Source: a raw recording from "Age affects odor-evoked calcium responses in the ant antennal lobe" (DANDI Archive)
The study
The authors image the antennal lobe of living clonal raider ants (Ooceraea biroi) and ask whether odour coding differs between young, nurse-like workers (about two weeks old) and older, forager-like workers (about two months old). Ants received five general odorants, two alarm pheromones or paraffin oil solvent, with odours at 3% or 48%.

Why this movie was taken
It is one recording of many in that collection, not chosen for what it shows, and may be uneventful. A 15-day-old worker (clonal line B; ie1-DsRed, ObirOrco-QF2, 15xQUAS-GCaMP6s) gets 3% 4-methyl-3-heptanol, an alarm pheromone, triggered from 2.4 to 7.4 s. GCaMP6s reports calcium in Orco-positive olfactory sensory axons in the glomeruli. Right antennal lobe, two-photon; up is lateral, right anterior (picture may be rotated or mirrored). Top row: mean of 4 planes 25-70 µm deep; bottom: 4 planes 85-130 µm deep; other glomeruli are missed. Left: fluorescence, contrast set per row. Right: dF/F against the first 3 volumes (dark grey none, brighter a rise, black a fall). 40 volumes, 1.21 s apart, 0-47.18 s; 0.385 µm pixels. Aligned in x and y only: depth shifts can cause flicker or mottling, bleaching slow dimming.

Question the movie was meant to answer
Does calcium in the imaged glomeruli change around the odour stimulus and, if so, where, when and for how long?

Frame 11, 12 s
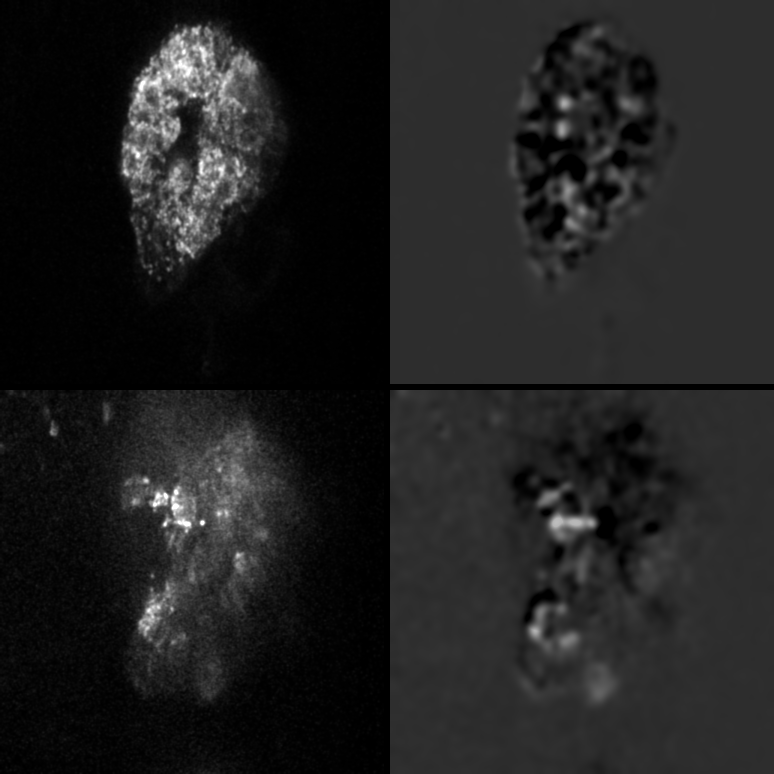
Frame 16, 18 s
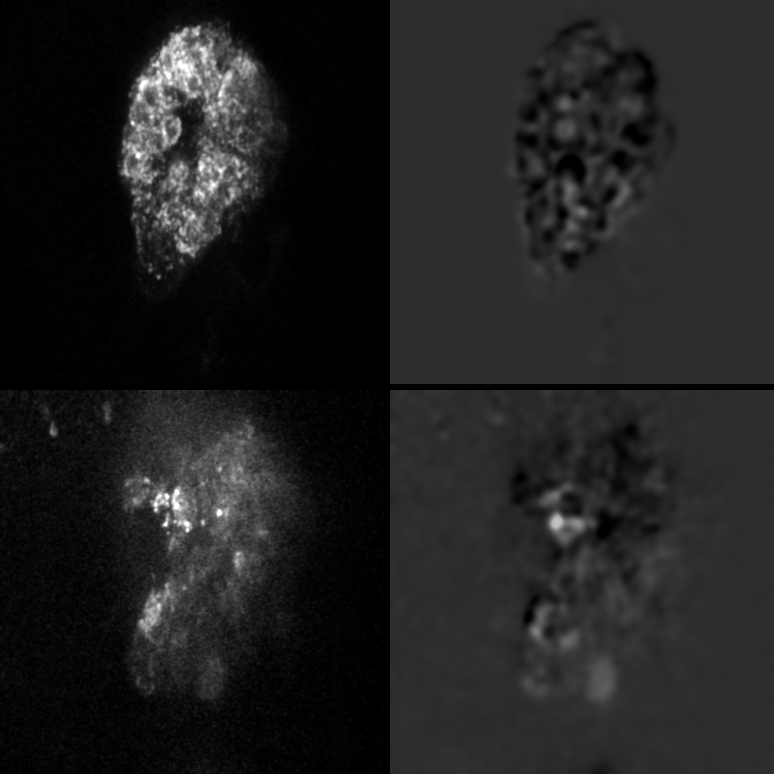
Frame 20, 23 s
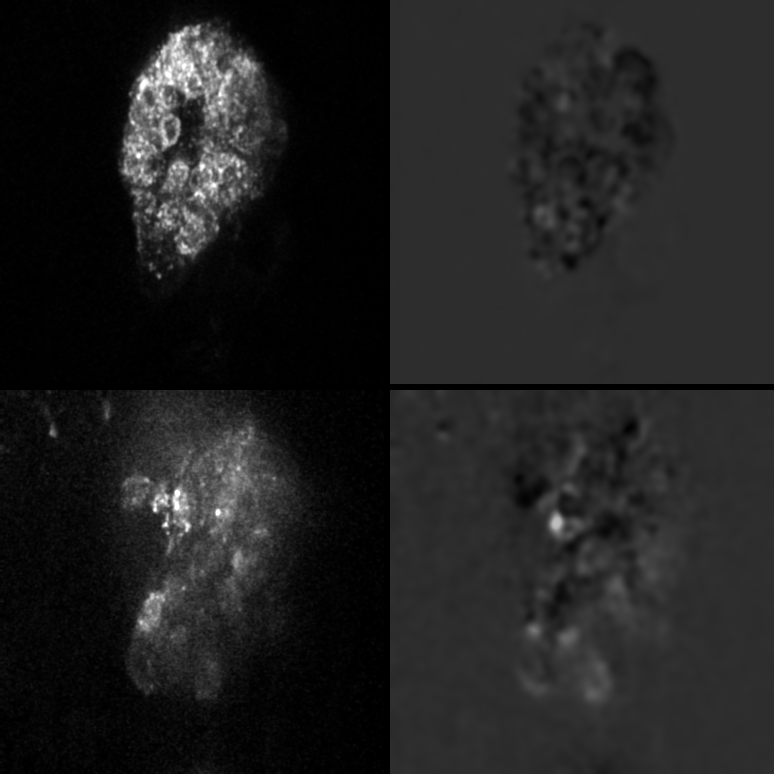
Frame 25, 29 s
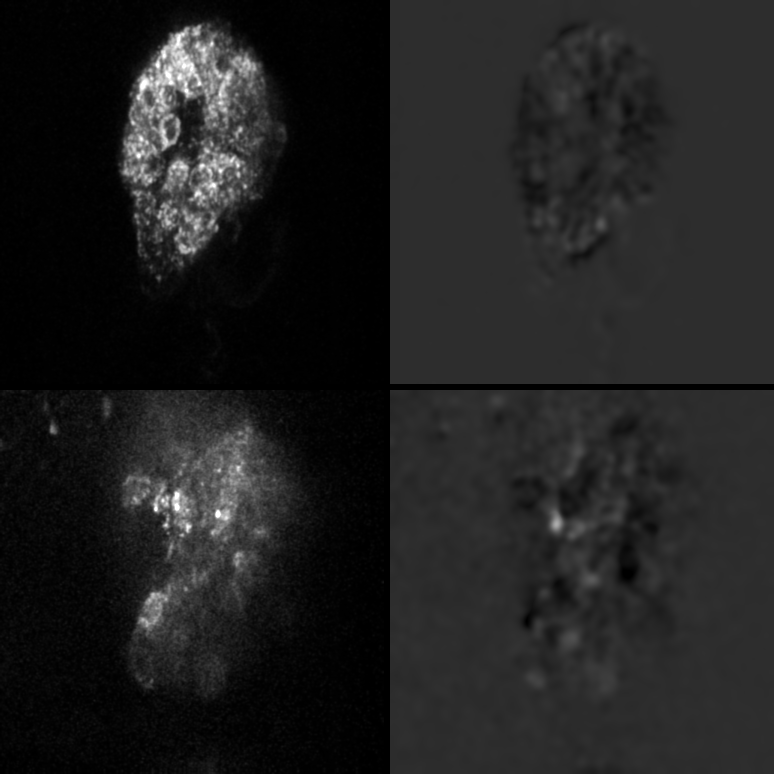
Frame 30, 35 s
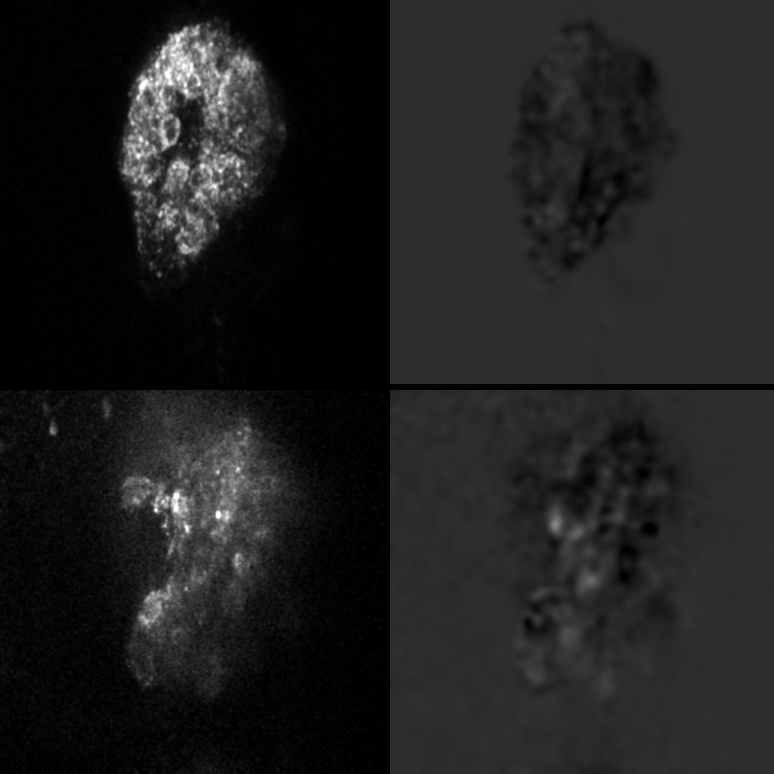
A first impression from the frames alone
One medial glomerulus gains calcium slowly after the pheromone trigger and keeps it for tens of seconds. Seen: the oval is flat at 6 s, visible by 8 s, strong from 12 to 18 s, still raised at 28 s and near rest by 44-46 s. It fills evenly, with no clear paired loss. It stays high while most movement-linked changes fade and does not return with the 47 s jolt. Known: GCaMP6s decays within a few seconds, so sensor kinetics alone would not normally hold a plateau this long after a 5 s trigger. Inference: terminals of one receptor class probably keep receiving drive, from lingering odour, slowly adapting receptors, slow calcium clearance or altered presynaptic control. Earlier notes report the site also brightening to 3-hexanone, so it may be broadly tuned.

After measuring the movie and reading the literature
Pheromone keeps one ant smell glomerulus active long
In a living ant, one small odour-processing unit lights up about six seconds after an alarm-pheromone puff is triggered and takes roughly twenty more seconds to fade, which looks like a real but ordinary slow odour response.

Two tests that the claim needs could not be run: no solvent trial was offered, and the odour pulse was not recorded. What follows is what the pixels show; causes are untested.

Axons bearing one receptor type usually gather in one glomerulus (established knowledge), so a single brightening oval is a candidate for one receptor class answering the pheromone. An oval at the medial edge of the deep planes begins to rise at 7-8.5 s, stands mostly 60-80% above baseline from 11 to 23 s, about 50% until 28 s, and is near rest from about 33 s. It is crisp in raw fluorescence.

The lobe shifts in depth from about 5 to 17 s, overlapping the rise. Three checks speak against this as the cause: the shallow planes are nearly back by 19-23 s while the oval is still up; a motion model fitted outside the response leaves +60% at 18-28 s; and 9 of 9 frames there exceed their nearest-matching frames. Against me, those matches are imperfect, motion alone explains 35% of the variance, and fitting both reduces the step to 55%. Amplitude and length may therefore be coloured by averaging four planes 15 µm apart. None of 211 other positions matched the oval early or late, though one reached 70% late.

A discrete oval appears in 3 of 4 pheromone trials, in 2 of 3 young ants. In the third ant the whole lobe responds. One older ant given isopropanol lacks it, a weak control. The same ant's replicate is weaker and shorter, half-fallen at 17-22 s against 28-29 s; the second ant's oval half-falls near 23 s. The longest plateau is thus one trial of three.

The first reader's idea of continued drive is partly supported. Responses begin at 7-10 s in all five young-ant movies, suggesting odour arrives well after the trigger; the Methods describe a 3 s delay and treat frames 9-14 as peak. Even so, a late 5 s pulse with sensor decay of 1-5 s should half-fall by 13-16 s (assumed values), so a tail remains. But it is not special to this oval: other responding sites have median half-falls of 24-33 s in the second ant, third ant and 3-hexanone movie. Lingering odour, slow adaptation and slow calcium clearance are unseparated. The 3-hexanone response may be spill.

The paper plots pheromone glomeruli at 48% and notes slow decline only for 3-hexanone in PGb. The nearest known result is slow sensory-neuron responses in Drosophila (also 33), with slow return in carpenter ant projection neurons. In plain terms: a real, repeated but ordinary slow odour response.

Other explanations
1. Depth shift brings a brighter glomerulus into the planes. For: the lobe moves from 5 to 17 s, just before the rise; motion components explain 35% of the variance; planes are 15 µm apart while the oval is about 8 x 12 µm, so sampling between planes can change brightness. Against: survives regression and frame matching, absent in the jolt; seen in the second ant with index mostly 0.90-0.97. About 8% as whole cause, 40% that it affects amplitude or apparent length.
2. Valve, air-flow or mechanical response. For: untested here, no paraffin movie. Against: absent with isopropanol in 1 older ant (weak control: age and odour both differ); the authors screened each ant with paraffin for constant baseline. About 7%.
3. Glomerulus-specific slow receptor kinetics or presynaptic control. For: half-fall is well after the sensor-only expectation. Against: other sites fade as late or later in the second ant, third ant and 3-hexanone movie; replicate shorter. About 10-20%.
4. Spill from a neighbour. Against: sharp edges, low flanks. Below 5%.

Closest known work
Nearest: PMC5696509 (opened, passages): Drosophila sensory neurons imaged in the antenna; slow responses generally not back to baseline within 15 s, specific to odorant and neuron; photoionisation profiles differed among odorants, yet fast and slow stimuli could both give slow responses. Same: slow sensory-neuron calcium. Differs: species, site (antenna not glomerulus), and stimulus control.
PMC11265976 (opened): same dataset; time series of pheromone glomeruli at 48%; slow decline noted only for 3-hexanone in PGb.
PMC2841603 (opened, passages): carpenter ant projection neurons, 1 s pulses, slow return over several seconds. Differs: second-order neurons.
PMC5960692 (opened): Drosophila receptor axons in the antennal lobe; median 27% of responses prolonged past a 10 s odour.
PMC10334690: tried from memory, not in the open collection, not read.
Left as new: only a description of the timing at 3% in ant sensory terminals, in 3 trials of 2 ants.

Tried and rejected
Depth motion as whole cause: rejected. Peak-seeking ROIs landed on the dim lower rim and inflated dF/F to 176%; replaced by centred ROIs. The lobe mask of a check covered almost half the panel (68,786 px), so its percentile is not used; its blind scan still ranks the oval as the largest of five clusters (1,438 px), the others in motion-mottled tissue. Grid half-falls for the main movie (median 27.8 s) may include the oval and motion mottle, so they are not used as neighbours. The below-lobe region is too dim for dF/F. First script failed on an import. Searches found no closer ant or bee report; PMC13733831 gave no match.
Could processing have made it? Temporal excerpting no (all 40 volumes). The dF/F display no (visible in raw panel). Averaging 4 of 33 planes with x-y alignment only could alter amplitude and length through depth shifts, but is unlikely to create a local rise in 3 of 4 pheromone trials.

